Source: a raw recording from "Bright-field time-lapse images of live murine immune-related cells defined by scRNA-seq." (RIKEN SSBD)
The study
The depositors filmed single live mouse cells in bright field, then isolated each with an automated cell picker and profiled it by single-cell RNA sequencing, which assigned its type. One set covers three cell lines (T cell, leukemia, hematopoietic progenitor); the other covers primary blood CD4+ T, CD8+ T and B cells.

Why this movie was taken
It is one of many recordings pairing a cell's appearance over time with its sequenced type; it was not chosen for any event. It shows one cell assigned to the T cell line, apparently imaged in a mixture of the three lines (inferred from the file name). No treatment or stimulus is recorded; medium, temperature and substrate are unknown. Greyscale transmitted light, Nikon Ti2-E, 20x objective, one focal plane; there is no reporter, and brightness depends on optical contrast and focus. 30 frames, 1 min apart, 0 to 29 min. The field is 32 x 32 µm, enlarged 4x by interpolation to 0.08 µm per pixel, with fixed contrast and no frames dropped or averaged. The crop appears re-centred on the cell in each frame (inferred), so travel cannot be read and neighbours or debris may shift.

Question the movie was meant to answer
What do the outline, size and internal texture of a live T-line cell look like, and do they change over 29 min?

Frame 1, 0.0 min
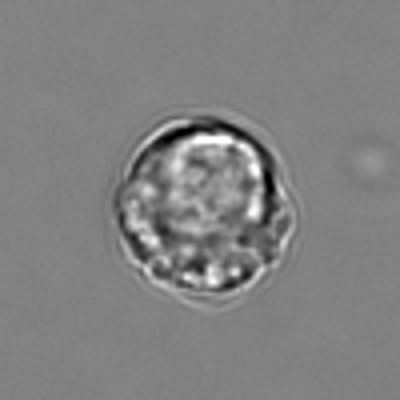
This is a single living mouse cell, later assigned by its transcriptome to a T-cell line. Lines of this kind generally grow as large, cycling lymphoblasts: a big nucleus, a cytoplasm holding mitochondria, vesicles and sometimes lipid droplets, and an actomyosin cortex under a folded membrane. Cortical tension pulls an unattached cell toward a sphere, while local actin growth or weakening of the cortex pushes out ruffles or blebs. With no stimulus recorded, the movie probes how much outline, size and interior vary at baseline over half an hour.

The cell is now rounded and about 14 µm across, larger than a typical resting blood lymphocyte and consistent with a proliferating line. A smooth, mottled domain about 8 µm wide sits off-centre and is probably the nucleus. Refractile granules crowd the cytoplasm on the opposite side, giving the cell an internal polarity; they could be vesicles, lipid droplets or mitochondria, which unlabelled contrast cannot separate. On one flank, beside the end of the nuclear domain, the cortex bulges into a low, pale protrusion with few granules, either a small bleb or a ruffle. The edge is otherwise continuous, with no elongated uropod, division furrow or fragmentation, so the cell looks intact, though one frame cannot establish its viability.

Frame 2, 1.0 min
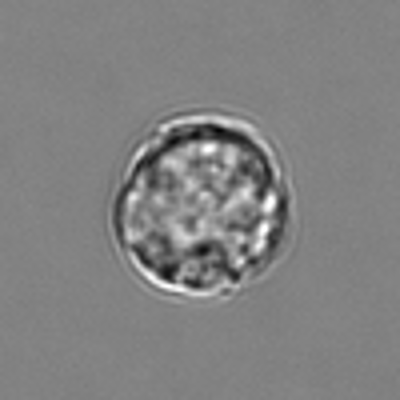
The cell reshapes its surface within a minute while keeping its size, as a soft, active cortex would. The pale flank bulge is gone, leaving a rounded edge with refractile granules just inside it, and a low, smooth cap now lies over the former nuclear side, ending in a small shoulder. A new notch indents the margin near the opposite pole. In other cells, actin and myosin reassemble under a bleb and pull it back within a minute or two, so retraction here and new bulging elsewhere is plausible. The diameter stays near 14 µm, arguing against marked swelling or shrinkage.

The interior has also rearranged: the nuclear domain has lost its clear border, mottling fills most of the cell, and the granule-rich crescent is less distinct. So broad a change in one minute probably reflects the cell rolling or shifting in focus, perhaps with some organelle movement. Rolling could also carry the bulge out of profile, so its retraction is not proven.

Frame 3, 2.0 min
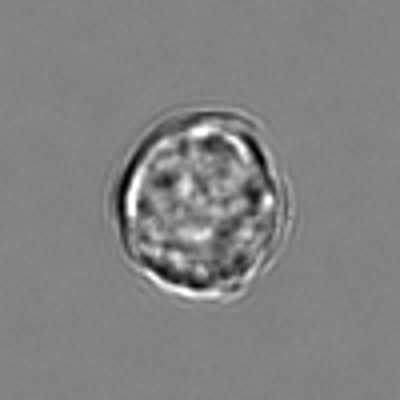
The cell keeps remodelling its margin around a stable body. The smooth cap at the former nuclear pole has persisted for a second minute and now reads as a thin, granule-free crescent about 1 µm deep, set off from the granular interior by a refractile boundary. That fits a shallow bleb or a broad ruffle that excludes organelles, but a fold seen edge-on would look similar. The adjoining flank has drawn in slightly, with a faint, pale rim outside it that could be a thin membrane fold or an optical fringe. The small notch near the opposite pole remains, so it is more than a one-frame fluctuation.

Inside, the row of refractile granules under that flank is reduced to one prominent spot, and the mottling has rearranged again without a clear nuclear border. Rolling or a focus change probably contributes, since edge contrast has also reversed along the far flank. The diameter remains about 14 µm, with no sign of swelling, sustained polarization or division.

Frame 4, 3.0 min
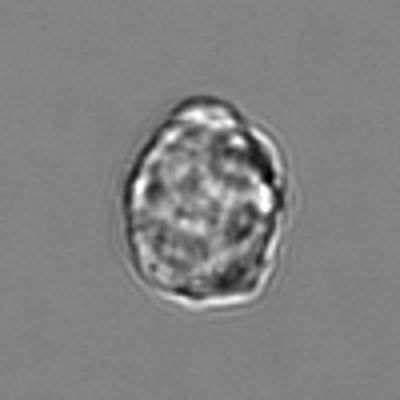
The cell is pushing out its cap and becoming egg-shaped. The shallow crescent at the former nuclear pole has become a narrower dome, about 5 µm wide and 2 µm high, while the long axis has grown from roughly 15 to 17 µm and the width has fallen slightly, to near 12.5–13 µm. Organelles remain mostly below its base, as expected if pressure drives cytosol into a bleb where the cortex is weak or detached, although an actin-filled pseudopod could look similar. This growth strengthens the case for a real protrusion over a fold seen edge-on.

A second, low bulge now rounds out the adjoining flank, separated from the dome by an indentation, so the cortex is probably yielding at more than one site. The opposite pole is flatter and more angular, and its notch is no longer distinct. A refractile spot again lies under the flank and looks larger, but its surroundings have changed too much to show that it is the same granule or cluster. Rolling could contribute to the elongation, and one minute does not establish front–rear polarity.

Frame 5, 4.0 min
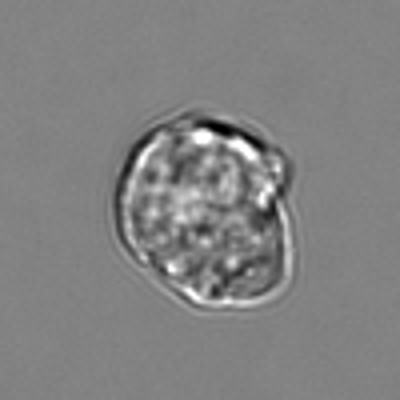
The cell has lost its dome within a minute and is now bulging elsewhere, so its egg shape was transient rather than the start of stable front-rear polarity. The former dome pole is a low arc with refractile material just beneath it, as expected if actomyosin reassembled under a bleb and pulled it in, although rolling could have carried the dome out of profile.

The adjoining flank now bears a small knob, roughly 2 µm across, with refractile spots in it and at its base. A sharp cleft separates it from a broad, smooth lobe that has filled out the formerly angular opposite pole. The lobe holds few granules near its edge, which suggests cytosol has flowed under a locally yielding cortex; a spreading actin-driven ruffle remains possible. The cleft is probably a membrane fold or local contraction, not a division furrow, since it indents only one side.

The cell is rounder overall, about 14 by 16 µm, so its shape has changed without clear swelling.

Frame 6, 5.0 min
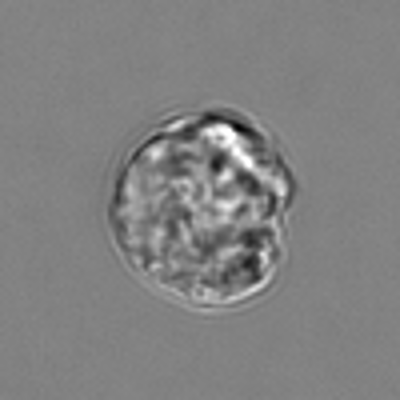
The cell is pulling in one protrusion while its surface yields on the other side of the cleft. The smooth lobe at the far pole has drawn in by roughly 1 µm, and coarse, refractile texture now reaches close to its edge. That is what a bleb would do as a new actomyosin cortex shrinks it and organelles re-enter, although a focus shift could also bring granules into view.

Across the cleft, the small knob has merged into a broader, low cap along the flank, up to about 2 µm deep. A refractile band marks its base, possibly granules held back by the old cortex, or simply a membrane fold. A thin blister also lifts beside the former dome pole, so several sites remain active.

The cleft persists but is shallower and still one-sided, which further weakens the case for a division furrow. Overall size is nearly unchanged, at about 14.5 by 16 µm, suggesting that cytosol is redistributed without marked swelling; rolling may contribute.

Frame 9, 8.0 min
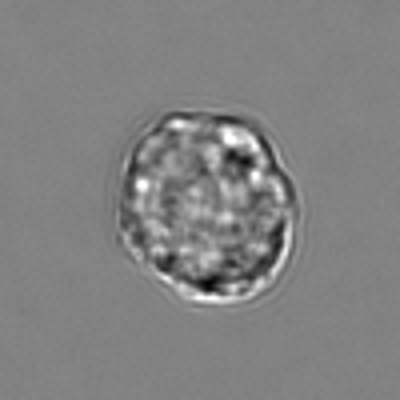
The cell completes another round of bulging and retraction, and its overall size ends where it began. The cleft fills out within a minute, briefly leaving a nearly round margin; this rules out the cleft as a progressing division furrow. By 7 min the surface has yielded at three sites: a granule-poor bulge about 2 µm deep opposite the former cleft, a smooth crescent near the old dome pole, and a small knob on the cleft side enclosing a refractile ring. A minute later the bulge and crescent have gone and the knob is only a low shoulder.

Such rapid reversal fits blebs driven by internal pressure and pulled back by a rebuilt actomyosin cortex, although brief ruffles or rolling could contribute. The cell now measures about 14 by 15.5–16 µm, with flattened facets and coarse granules mostly near its edge around a finer-textured centre, possibly the nucleus. Its profile area hardly changes as the bulges disappear, so their contents have probably been taken back into the body or shifted elsewhere under the surface, with no sign of volume loss.

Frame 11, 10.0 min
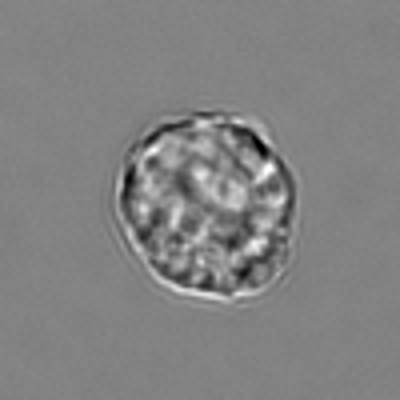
The cell puts out another set of bulges and pulls most of them in within about two minutes, so its cortex keeps yielding and recovering at several sites. At 9 min its faceted margin becomes scalloped, with low lobes separated by indentations; a minute later the outline is smooth again. The indentations form around the periphery and relax, which fits patchy contraction between shallow blebs rather than a division furrow. The cell's contrast is also at its lowest so far at 9 min, so a change of focus may alter how deep the scallops look.

Two sites remain slightly raised: a thin, pale blister where one lobe stood, and a finely textured cap set off from the coarse granules by a boundary, perhaps cortex at the base of a retracting bleb. A pale central patch about 5 µm long, possibly part of the nucleus, keeps its position between 9 and 10 min, suggesting that rolling does not explain all the smoothing. The cell is still about 14 by 15 µm, and its profile area varies by only a few per cent, so the bulging redistributes cytoplasm without evident shrinkage.

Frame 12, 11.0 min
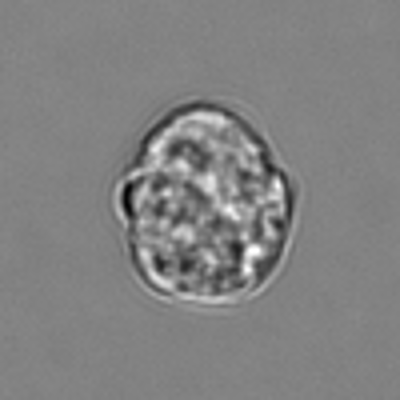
The cell is elongating again, changing in one minute from nearly round to a domed shape about 14 by 16 µm. One pole now forms a broad, smooth-edged dome about 10 µm across at its base. A shallow indentation on each side sets it off, as if a band of cortex were tightening and pushing cytoplasm toward a weaker pole. Unlike the earlier granule-poor blebs, the dome contains mottled texture almost to its edge, so this looks more like deformation of the cell body than membrane lifting off the cortex. The paired indentations are too shallow and brief to call a division furrow.

On one flank, a knob about 4 µm wide and 1 µm high stands out beside an indentation, partly because the neighbouring margin has drawn in. The blister seen at 10 min has merged into the dome's slope. The pale central patch is no longer distinct, and although bright granules again lie near the base of the former textured cap, they cannot be shown to be the same ones. The interior therefore neither supports nor excludes rolling as part of the change.

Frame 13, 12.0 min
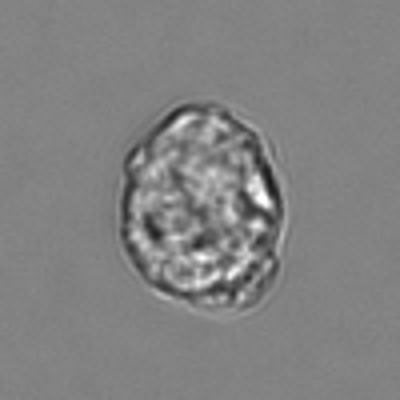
The cell shifts its bulging to the pole opposite the dome, so the one-sided push seen at 11 min has not become a lasting front. A crumpled lobe about 7 µm wide and 2 µm high now projects near the site of the earlier textured cap, set off on one side by a sharp notch. Its folded, granular texture differs from the smooth early blebs and fits a ruffle or a bleb wrinkling as its cortex contracts; one frame cannot tell which.

The paired indentations that framed the dome have mostly smoothed into a tapered end, further weakening the case for a division furrow. The flank knob has shrunk to a small bump nearer the dome. On the other flank, a bright patch about 3 µm long lies just inside the edge, perhaps a granule-free pocket, vacuole or membrane fold. The cell is now about 13 by 16.5 µm, so it has narrowed as it lengthened, without clear swelling. Rolling may contribute, since the internal texture has also rearranged.

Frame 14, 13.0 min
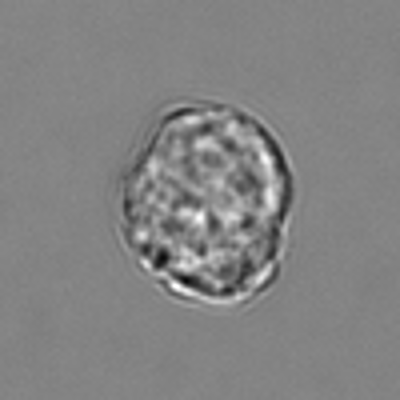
The cell pulls in its crumpled lobe within a minute and partly rounds up, to about 13.5 by 15.5–16 µm, but it stays elongated along the same axis as in the previous two minutes. The lobe comes and goes at one end while the body keeps its direction, so a short-lived body axis can outlast a single bulge. Only a thin, pale crescent, roughly 1 µm deep, remains at that pole, with a small step at one end where the notch was. This fits a wrinkled bleb being drawn back by contracting cortex. A collapsing ruffle remains possible, and edge contrast has also reversed at this pole, so a tilt or focus change may exaggerate the flattening.

The flank that held the compact bright patch has meanwhile bowed outward, and a longer, thinner pale band now follows its edge. A persistent vacuole is therefore less likely than a fold or granule-poor pocket spreading along the cortex as the surface yields. On the opposite flank the bump has gone, leaving a nearly straight facet. Dark spots now sit close to the margin near the retracted lobe, but the whole interior texture has changed, so rolling could account for their position as well as granule movement.

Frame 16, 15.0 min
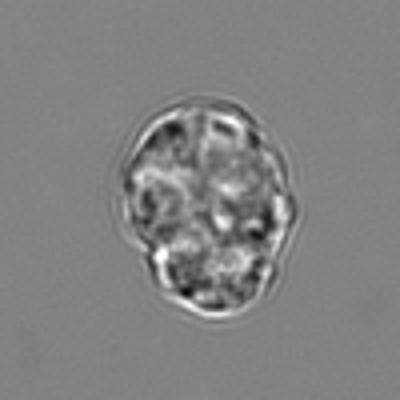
The cell pushes out again at the pole where its crumpled lobe had just been pulled in, so this site may be a recurrently weak or active patch of cortex. By 14 min a wrinkled, granular knob about 6 µm wide projects there, next to a smoother bulge. A minute later both have given way to one smooth-edged lobe, about 10 µm wide at its base and 4–5 µm deep, and the cell has lengthened from about 15.5 to 17 µm with its width near 13.5 µm.

Mottled material fills the lobe, so cytoplasm with organelles has probably been pushed into it, perhaps by a contracting ring of cortex at the paired notches on its base. The lobe is smaller than the rest of the cell and its neck is still broad, so this does not establish division; nor is it yet a lasting rear or front. Pale, curved bands and larger spots now divide the interior, possibly organelles or folds, though a focus shift probably coarsens them.

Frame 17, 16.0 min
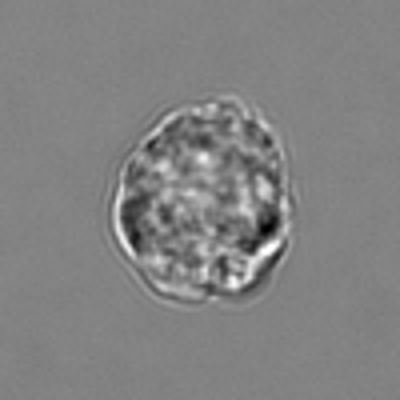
The cell takes its large lobe back into the body within a minute, so the paired notches at its base were not a progressing division furrow. That pole is now broadly rounded. The cell has shortened to about 14 by 16–16.5 µm while widening by up to 1 µm, so its profile area is unchanged. Cytoplasm and organelles have therefore probably flowed back and been redistributed as cortex around the lobe contracted and the neck relaxed, although a tilt could also foreshorten the lobe.

The same region is still active. A smooth, granule-free crescent, about 6 µm long and 1–1.5 µm deep, lies outside a bright band beside the retracted lobe, with a small cleft at one end. This fits a new shallow bleb, with the band marking old cortex or a membrane fold. A small bump also rises at the opposite pole.

The curved internal bands have given way to fine mottling, so they were probably transient folds or focus effects. A dark patch near one flank lies in a similar position, but the texture around it does not match well enough to exclude rolling.

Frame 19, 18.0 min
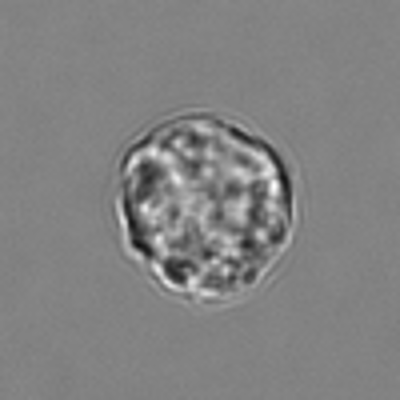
The cell goes through another burst of bulging and retraction, then settles into one of its rounder, more compact shapes. At 17 min the cortex yields around much of the periphery at once. The small bump opposite the retracted lobe broadens into a low dome, blisters rise along one flank, and a crumpled, granular knob about 5 µm wide emerges at the recurrently active pole. The neighbouring smooth crescent has already flattened, as expected of a short-lived bleb.

By 18 min most of this relief has been drawn in, leaving shallow facets and a small notch on one flank. The cell shortens from about 16 to 14.5 µm while staying near 13.5 µm wide, probably because rebuilt actomyosin cortex pulls the bulges back. Tilt could also foreshorten it, so volume loss is not established.

A bright band beneath the opposite flank at 17 min is weaker and shorter a minute later, so a transient fold or focus effect is likelier than a stable organelle. The return to a round outline again shows no lasting front–rear polarity.

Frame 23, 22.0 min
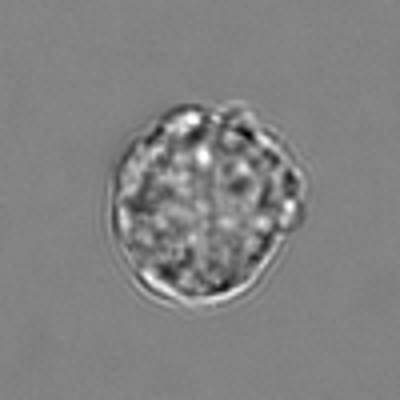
The cell goes through another cycle of local bulging, but the active sites move around its surface. At 19 min one pole begins to swell beyond a bright band. By 20 min it forms a lobe about 9 µm wide with a smooth, pale cap, a dark granular band near its base and a step at the side, as expected of cytosol pushed under a yielding cortex while organelles lag behind. A minute later the step has flattened and the lobe has merged into a tapered end, while one flank pushes out by about 1 µm into a blunt, mottled shoulder that makes the cell nearly triangular. By 22 min the tapered pole is smoothly rounded, the granules lie closer to its edge and the shoulder is less angular. Cortex recovery with organelle re-entry would explain this, though a focus change could contribute.

Meanwhile the opposite pole becomes uneven, and at 22 min it bears two small knobs beside a cleft, with another about 2 µm wide on the flank. The profile has grown every minute since 18 min, by about 15% in area, to about 15 by 16.5 µm, its largest so far. Several bulges standing out together, spreading or tilt could explain this as well as swelling, since cell height is not seen.

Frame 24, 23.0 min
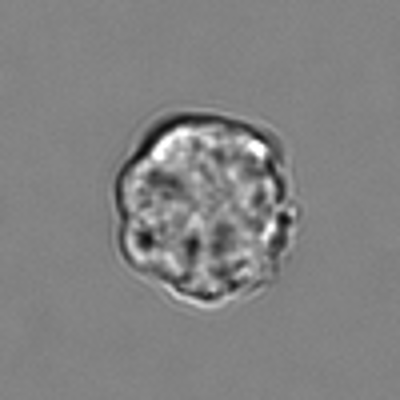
The cell shifts its surface activity again within a minute: the uneven pole smooths while the smoothly rounded one becomes scalloped. The two knobs and their cleft have given way to a broad, continuous arc, as expected if recovering cortex pulled them in, although new swelling could also have filled the cleft. Around the opposite pole and one adjoining flank, shallow notches now separate low lobes, each about 4–5 µm wide. Their mottled contents, including a dark spot about 1.5 µm across in one, suggest the cortex is bending the cell body between patches of contraction, rather than membrane lifting off as an empty bleb.

On the other flank, the small knob has been replaced by a crumpled, ragged strip about 4–5 µm long, perhaps a wrinkling bleb or a ruffle. The profile shrinks to about 14 by 15.5 µm, so the enlargement at 22 min did not persist and probably was not sustained swelling. Thicker, darker edges suggest a focus change, which may exaggerate the scallops.

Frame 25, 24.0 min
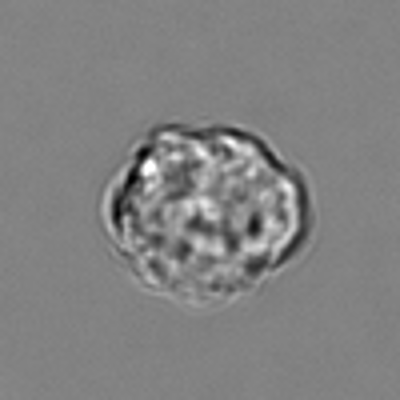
The cell swaps its axes within a minute: it widens between its flanks and shortens between its poles, so the long axis swings by nearly a right angle while the profile area stays the same. It goes from about 14 by 15.5 µm to 14 by 16.5 µm. Cortex yielding on both flanks while the poles draw in would do this without any gain in volume, but rolling of an already elongated cell could look alike.

The crumpled strip has given way to a smooth cap about 8 µm long and 1–1.5 µm deep, bounded inside by a bright band and ending in a sharp step. Renewed bleb growth at that site, with organelles held behind old cortex or a membrane fold, would explain this, although a spreading ruffle remains possible. On the opposite flank, the scalloped lobes are replaced by a thin, pale blister outside a dark band, more like membrane lifting off cortex than bending of the cell body. The formerly smooth arc now carries a shallow dent, perhaps a new patch of contraction. The formerly scalloped pole has become faint, so its apparent smoothing may reflect tilt or focus. The dark spots are rearranged and cannot be matched, so the interior does not show whether the cell rolled.

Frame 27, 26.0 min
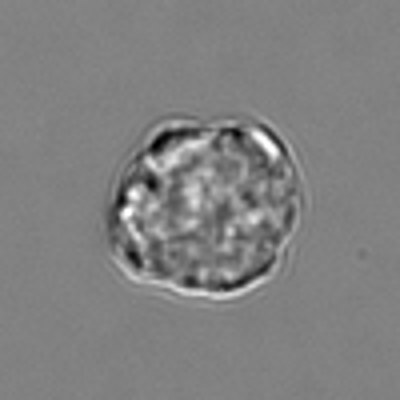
The cell draws in the bulges on both flanks while its cortex yields at new sites nearby. By 25 min the smooth cap has lost its sharp step and mottled texture reaches closer to its edge, as expected when a bleb shrinks and organelles re-enter. The opposite blister has narrowed to a knob about 2 µm wide, and the dent between them has filled out.

A minute later the knob is gone and a shallow dent again separates two low lobes. One encloses a granule-poor pocket about 5 µm long above a bright, angled band, probably a new bleb over old cortex or a membrane fold. Beside the other lobe, a compact bright patch has become a thin strip along the edge, so a fold or changing focus is likelier than a fixed vacuole. Another low bulge appears on the former blister flank, outside refractile granules.

The cell is briefly more compact at 25 min, about 14.5 by 15.5 µm, so the flank-to-flank widening at 24 min was transient. By 26 min it is elongated again, about 14 by 16.5 µm, obliquely from that low bulge toward the lobe beside the strip. Its profile area changes by only a few per cent, so cytoplasm has probably been redistributed; reorientation may contribute.

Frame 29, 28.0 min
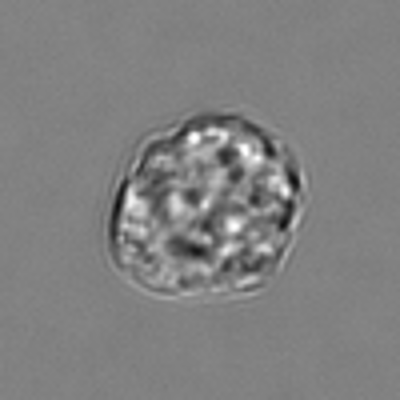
The cell goes through another short bulge-and-retract cycle, with its cortex giving way at neighbouring sites while its body keeps an oblique elongation. By 27 min the dent between the two low lobes has filled out, and a knob about 3 µm wide and 1–1.5 µm high stands near the site of the bright strip, next to a low blister on the flank. The strip itself is no longer distinct, which supports a transient fold or granule-poor pocket over a vacuole. A minute later the knob is gone, leaving a broader dome with a step at one side and a shallow notch at the other. Recovering actomyosin cortex could have pulled the knob in or its contents could have spread into the dome; tilt may also have hidden it.

The bulge outside the refractile granules has flattened by 27 min. At 28 min refractile spots lie beneath the dome as well as near the original flank, but they cannot be matched individually. The long axis keeps its oblique direction at both times, so the outline gives no sign of a large in-plane turn; tilt or a smaller roll remains possible. The coarser interior probably reflects focus. The profile, about 14–14.5 by 16.5 µm, remains within its earlier range.

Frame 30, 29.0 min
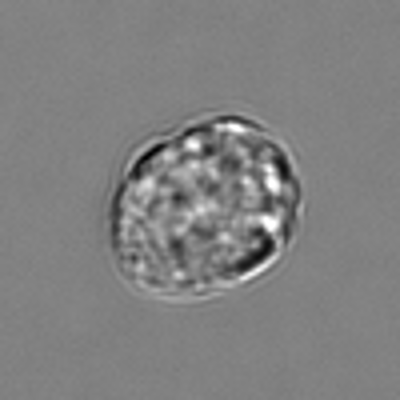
The cell draws in one flank while its cortex yields on others, narrowing slightly from about 14–14.5 to 13.5 µm across, with its long axis still near 16 µm and pointing the same way as in the previous two minutes. The rounded corner opposite the step beside the dome has become a nearly straight facet, lined inside by a dark band about 4 µm long. Local actomyosin contraction could flatten it, although tilt or focus may exaggerate the band. The dome has narrowed to a low cap over a bright band, and the step has softened as the flank next to it fills out. Near the facet, a thin, pale blister lies outside bright, refractile patches, probably membrane lifting off the cortex while organelles stay behind. The interior is finer and cannot be matched spot for spot, so rolling remains possible.

Over 29 min the profile has stayed within about 13–17.5 µm without sustained swelling or division. An elongated axis has held for several minutes at a time, at 11–16 and 26–29 min, without becoming a lasting front and rear. The persistent feature is brief, shifting surface activity, probably mostly blebbing. The intact outline shows no fragmentation, but this cell alone, without a viability marker, cannot show whether the activity is normal for the line or reflects mild stress.

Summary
This T-line cell behaves like a soft body under tension. Its actomyosin cortex probably pulls it toward a sphere, while internal pressure pushes cytosol out wherever the cortex weakens or detaches, until a rebuilt cortex draws the bulge back. The outline fits such a cycle, though no cortical protein was imaged. A dome at 3 min was gone by 4 min. A one-sided cleft at 4–5 min soon filled out, and several bulges at 7 min were mostly drawn in by 8 min. The margin scalloped at 9 min and smoothed by 10 min. One pole bulged repeatedly from 12 to 17 min, including a large organelle-containing lobe at 15 min that was taken back by 16 min as the cell widened. Activity then moved around the surface: a lobe at 20 min, a flank shoulder at 21 min, knobs at 22 min, scallops at 23 min, flank bulges at 24 min and smaller bulges to 29 min. Beneath these events the body kept one elongated axis for several minutes at a time (11–16 and 26–29 min). The axis turned by nearly a right angle at 24 min. The cell neither divided, fragmented nor kept a front and rear. Rolling and focus changes probably account for some of the apparent remodelling.

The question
The movie answers partly. The outline is clear: the cell is rounded and intact, but its margin changes almost every minute, by about 0.4 µm on average and about 1 µm at the most active site. Its size stays within about 13–17.5 µm. Profile area varies by only about 3% around its mean, from its smallest at 18 min to its largest at 22 min, with at most a weak trend, although a single profile cannot measure volume. Internal texture is answered least well. A probable nucleus and granule-rich crescent stand out at 0 min, but from one minute to the next the interior resembles itself little more than frames ten or more minutes apart, even allowing for modest in-plane rotation. Organelle movement is therefore inseparable from rolling or defocus. One cell also cannot represent the whole line, but three other cells of this line filmed in the same way reshape their margins at similar rates (about 0.3–0.4 µm per minute), so this cell is not unusual in that respect.

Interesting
Bulges often disappear within one or two minutes, suggesting rapid cortical repair. Blebs in other cells grow within tens of seconds [PMC9337749] and retract over one to two minutes [PMC4632591], so one frame a minute probably misses many. I am moderately confident that many are blebs, but ruffles remain possible. Imaging labelled F-actin, myosin and membrane every few seconds, with and without blebbistatin or a ROCK inhibitor, would test this.

One pole bulged repeatedly at 12–17 min while the long axis barely turned, which could mean a locally weak cortex or weak membrane attachment, perhaps an unstable attempt at polarity. In human T cells, disrupting microtubules replaces stable polarity with blebbing, and ROCK inhibition restores it [PMC2808253]; partial loss of Arp2/3 also makes primary T cells bleb [PMC7028084]. Whether either pathway matters here is a guess. Confidence is low, because rolling prevents following a fixed patch. Labelled ezrin and a nuclear or centrosome marker, filmed in 3D, would show whether the site is fixed, and adding chemokine or confinement would test whether it stabilises.

Some bulges look granule-poor (7 and 24 min), whereas others contain mottled material (11 and 15 min), suggesting both membrane detachment and deformation of the whole body. Confidence is low to moderate because focus varies. Membrane, cortex and mitochondrial dyes in 3D could separate these. Similar activity in other cells of the line argues against damage peculiar to this cell, but not against stress shared by all; a viability dye would test that.

